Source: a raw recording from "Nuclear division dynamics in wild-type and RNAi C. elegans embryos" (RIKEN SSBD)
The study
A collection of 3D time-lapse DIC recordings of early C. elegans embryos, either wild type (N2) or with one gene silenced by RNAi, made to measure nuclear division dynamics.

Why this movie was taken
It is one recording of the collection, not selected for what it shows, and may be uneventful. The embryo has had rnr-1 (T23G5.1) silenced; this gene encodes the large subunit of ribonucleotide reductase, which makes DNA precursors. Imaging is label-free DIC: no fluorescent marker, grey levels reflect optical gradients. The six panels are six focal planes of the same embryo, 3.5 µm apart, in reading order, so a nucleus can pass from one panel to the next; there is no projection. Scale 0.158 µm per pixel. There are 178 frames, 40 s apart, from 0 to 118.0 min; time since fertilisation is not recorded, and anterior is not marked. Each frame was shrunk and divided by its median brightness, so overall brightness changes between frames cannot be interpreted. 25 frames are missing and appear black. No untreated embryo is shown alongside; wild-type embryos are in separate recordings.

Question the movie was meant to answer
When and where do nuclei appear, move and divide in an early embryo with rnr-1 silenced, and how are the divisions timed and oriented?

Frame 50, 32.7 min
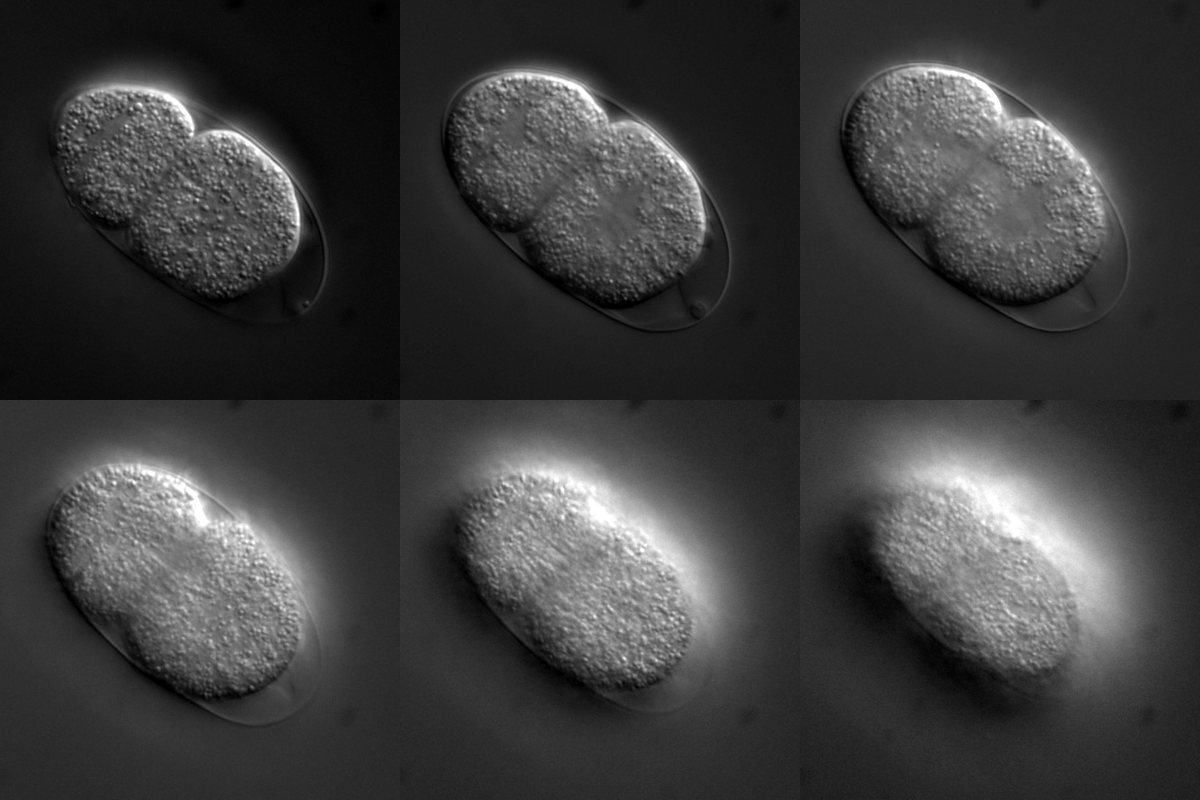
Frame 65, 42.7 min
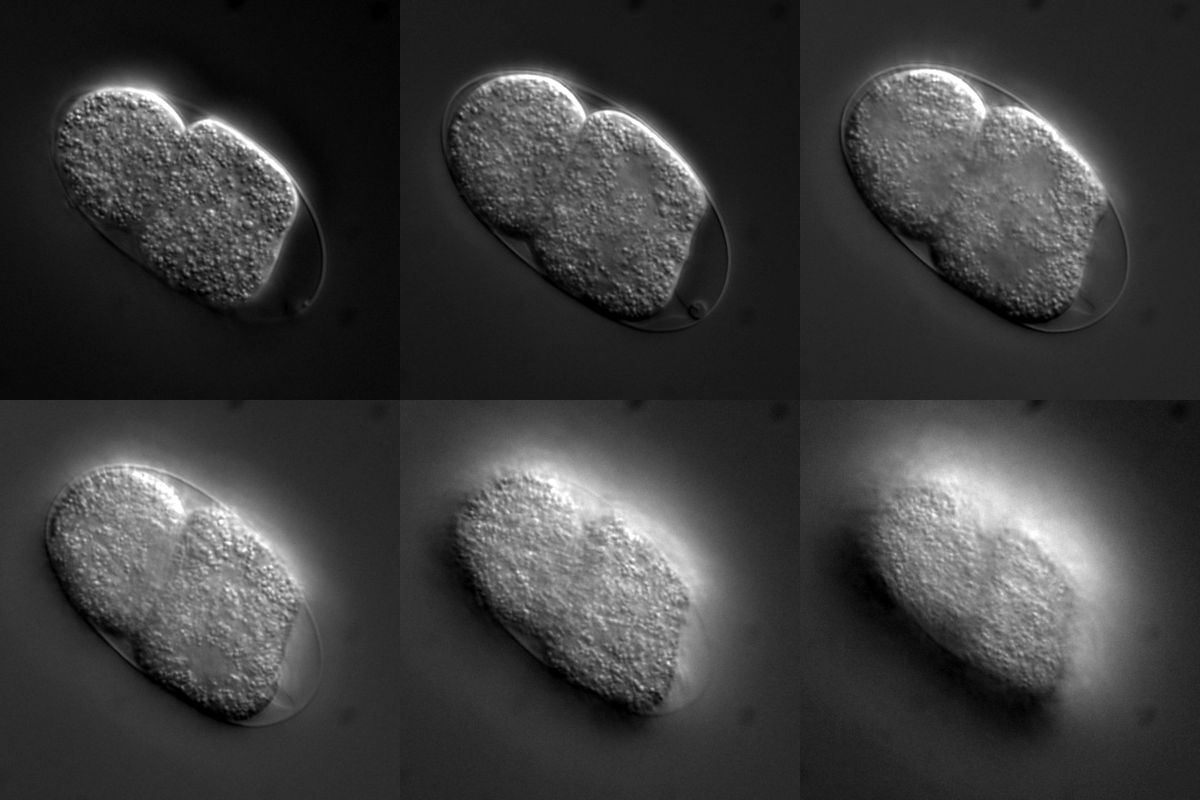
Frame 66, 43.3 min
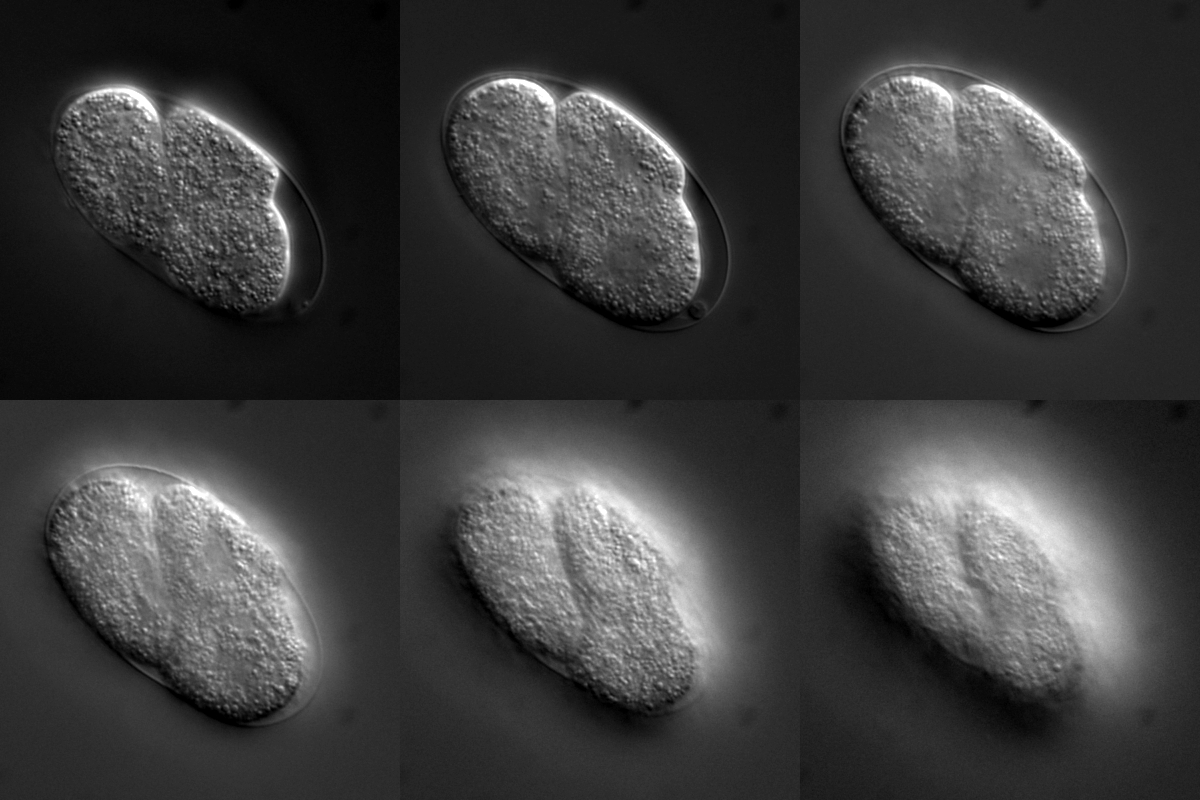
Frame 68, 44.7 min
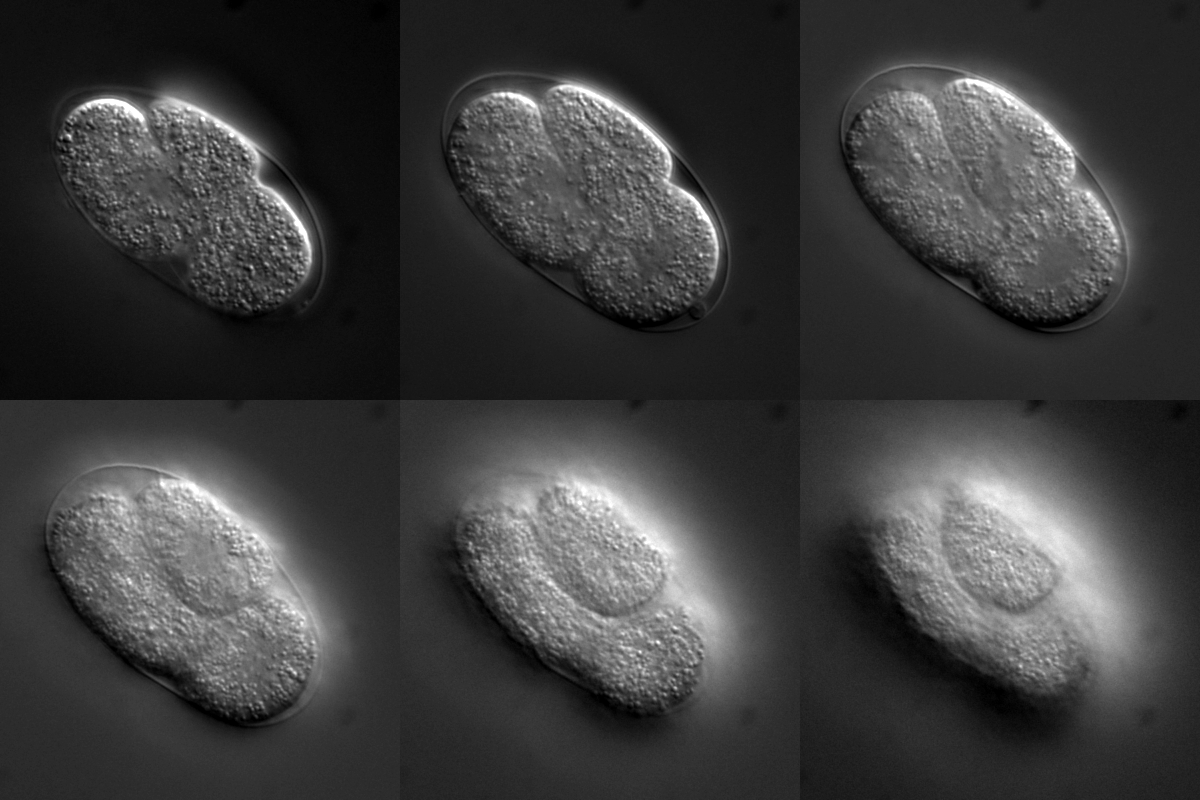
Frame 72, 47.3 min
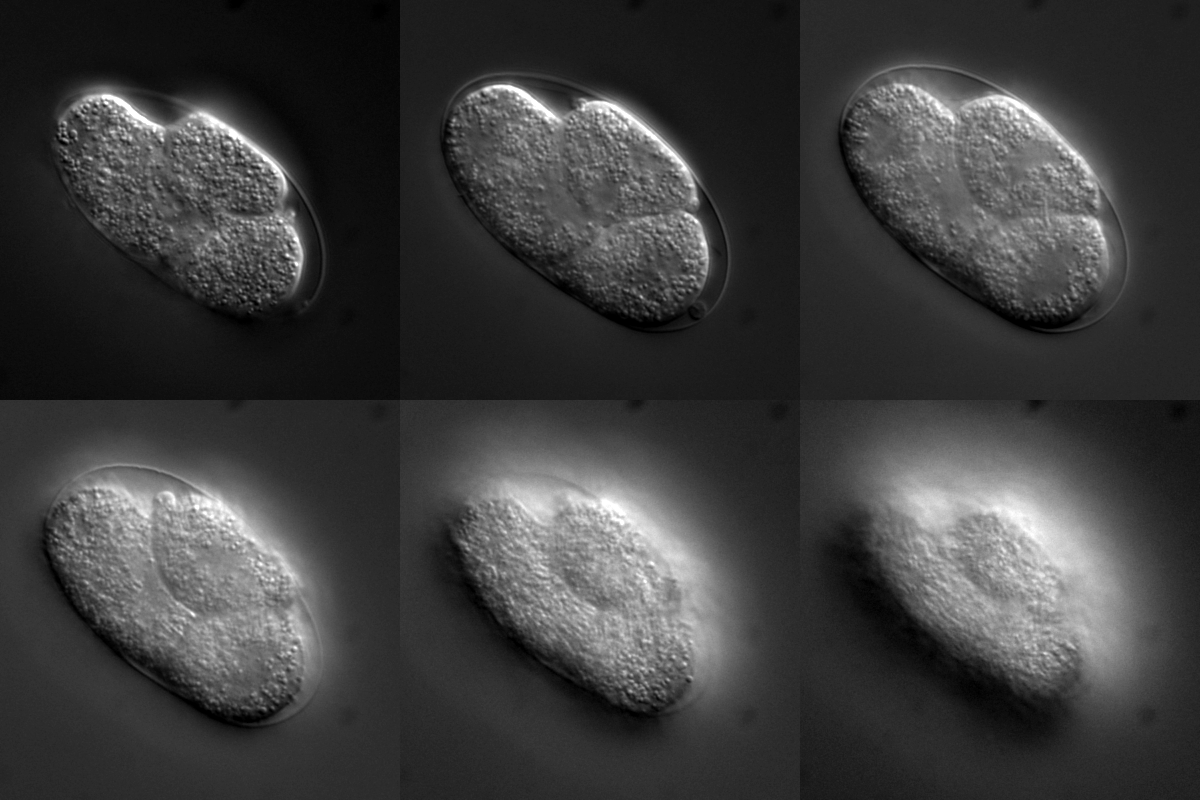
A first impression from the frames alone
The embryo seems to skip one nuclear generation: AB and P1 show no recognisable nucleus, yet two of their daughters build clear nuclei. Seen: the pronuclei are gone by about 24 min and no sharp nucleus is followed in AB or P1 up to their furrows (43 and 48 min). ABp then shows a smooth nucleus at 50.0 min and EMS by 51.3. Known: wild-type recordings of the collection show nuclei within about 3–5 min of first furrowing. Inference: the DNA must have spent a whole cycle out of sight, perhaps stretched across the division plane, poorly enveloped or in fragments too small for DIC. The second mitosis may then have gathered it into a form that can build a nucleus. A dNTP defect would be expected to worsen with each cycle, so later recovery of nuclei is odd.

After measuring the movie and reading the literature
Smooth patch between two cells, nuclei appear later
In one worm embryo short of DNA building blocks, no ordinary round nucleus is seen in the first two cells; a smooth patch, possibly trapped DNA, sits at the wall between them, and after the next division clear nuclei appear on both sides of that wall.

First, what failed or could not be run. This is one embryo with no DNA or envelope marker and no second rnr-1 recording. Tracking the boundary patch into the later nuclei failed: its texture signal weakens and jumps between places in frames 65-72. So its identity and fate are inferred.

In wild type, AB and P1 rebuild round nuclei soon after first cleavage: 8 of 8 cells in 4 of 4 embryos. In the rnr-1(RNAi) embryo, no rimmed round nucleus is seen in either of 2 cells between the first furrow (~29 min) and the AB furrow (~43 min). Pronuclei and later nuclei are visible in the same movie. One measurement goes against a clean reading: a central clear zone in AB overlaps nuclei in texture and outline. By eye it starts as a spindle pole, lacks a rim and gives way to two poles, so I take it for an aster.

The first reader missed a granule-poor patch on the AB/P1 boundary. With a common cytoplasm reference, it is below 0.35 in 15 of 15 readable frames from 50 to 64 in panel 3, against 0 of 146 wild-type panel-frames from four embryos and 1 of 30 on lines moved into the cells; wild-type nuclei give 13 of 16. It is largely confined to that panel, and by the radial measure it resembles an aster more than a nucleus. The cut-off and line were chosen after seeing the images.

After the second division, clear nuclei are seen in 2 of 4 cells, an AB daughter and EMS, on opposite sides of the old boundary, and enlarge.

The best explanation, about 75%, is a 'cut' first division: under-replicated chromatin bridged the division plane while centrosomes and cleavage continued, and each side was later enclosed in the adjacent daughter. Clear cytoplasm at a stalled furrow, a nucleus hidden in the AB clear zone, and micronuclei below DIC visibility remain possible. No projection or averaging was involved; shrinking and 3.5 um spacing could hide small nuclei.

The nearest paper opened, PMC4521082, already reports first-cycle cut, massive anaphase bridging and delayed envelope breakdown after rnr-1 RNAi. It also states that decondensation is normal, so later nuclei are not paradoxical. PMC5820297 shows replication-defect bridges trapped at the cleavage plane. What may be new is only the sequel: a missed nuclear generation followed by nuclei in the two granddaughters flanking the first boundary. Histone and nucleoporin imaging to the four-cell stage would test it.

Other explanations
Probabilities of the main account; micronuclei may also accompany the first. 1) Patch is clear cytoplasm at a stalled or regressing furrow, chromatin elsewhere (~10%). For: no DNA marker, aster-like texture, not tracked into nuclei. Against: persistent, 15 of 15 frames, 0 of 146 in wild type; nuclei later appear beside the boundary. 2) AB's central clear zone is or hides a poorly rimmed nucleus (~8%). For: overlaps nuclei. Against, by eye: starts as a spindle pole, no rim, gives way to two poles. 3) Only micronuclei below DIC visibility, scattered (~5%). For: not excludable. Against: does not explain the patch. 4) Ordinary nuclei missed (~2%). Against: pronuclei and later nuclei are visible in the same panels; wild type 8 of 8 cells.

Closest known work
NEAREST, opened: PMC4521082. Same gene, stage and phenotype class: rnr-1 was selected among factors with a first-cycle cut phenotype in Phenobank DIC movies; defective condensation, massive anaphase bridging, delayed envelope breakdown. Differs: the passages read do not follow chromatin to the four-cell stage. Left as new, if real: nuclei absent for one generation, then present in two granddaughters flanking the first boundary. PMC5820297 (opened): hydroxyurea or mcm-7 RNAi bridges trapped at the cleavage plane, processed by LEM-3; 32% of lem-3; slx-4 embryos fail cytokinesis. Not rnr-1. PMC2660272 (opened): clk-2 with atl-1 RNAi, divisions where often only one daughter got an intact nucleus; fragmented nuclei in DIC. PMC5058509 (opened): hydroxyurea delays early cycles, P1 more than AB; passages read concern timing. PMC3285610 (search abstract only): division defects in irradiated lem-3 embryos.

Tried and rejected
A check gave no output. A check's minima were contaminated by space under the eggshell; not used. A check's blobs merged asters and nuclei; used only for locating. A check: texture, edge and outline do not separate nucleus from aster reliably. A check: reference biased, superseded by a check. A check: tracking through frames 65-72 failed. Searches for the exact sequence found no description; the original div-1 paper was not retrieved. AB-P1 delay was not measured against wild type.
IMAGE PROCESSING: there is no projection or time averaging, so neither made the patch. Median division cannot create a local texture loss. Shrinking can hide small nuclei, and 3.5 um spacing can miss them. Blur lowers texture in deep panels; ratios are within a panel and shifted lines give a control (1 of 30), but local out-of-focus shadow at the furrow is not fully excluded. Missing frames (none in 41-74; 75, 77) do not account for the absence. Local contrast normalisation was used for viewing only; measurements used the supplied frames.

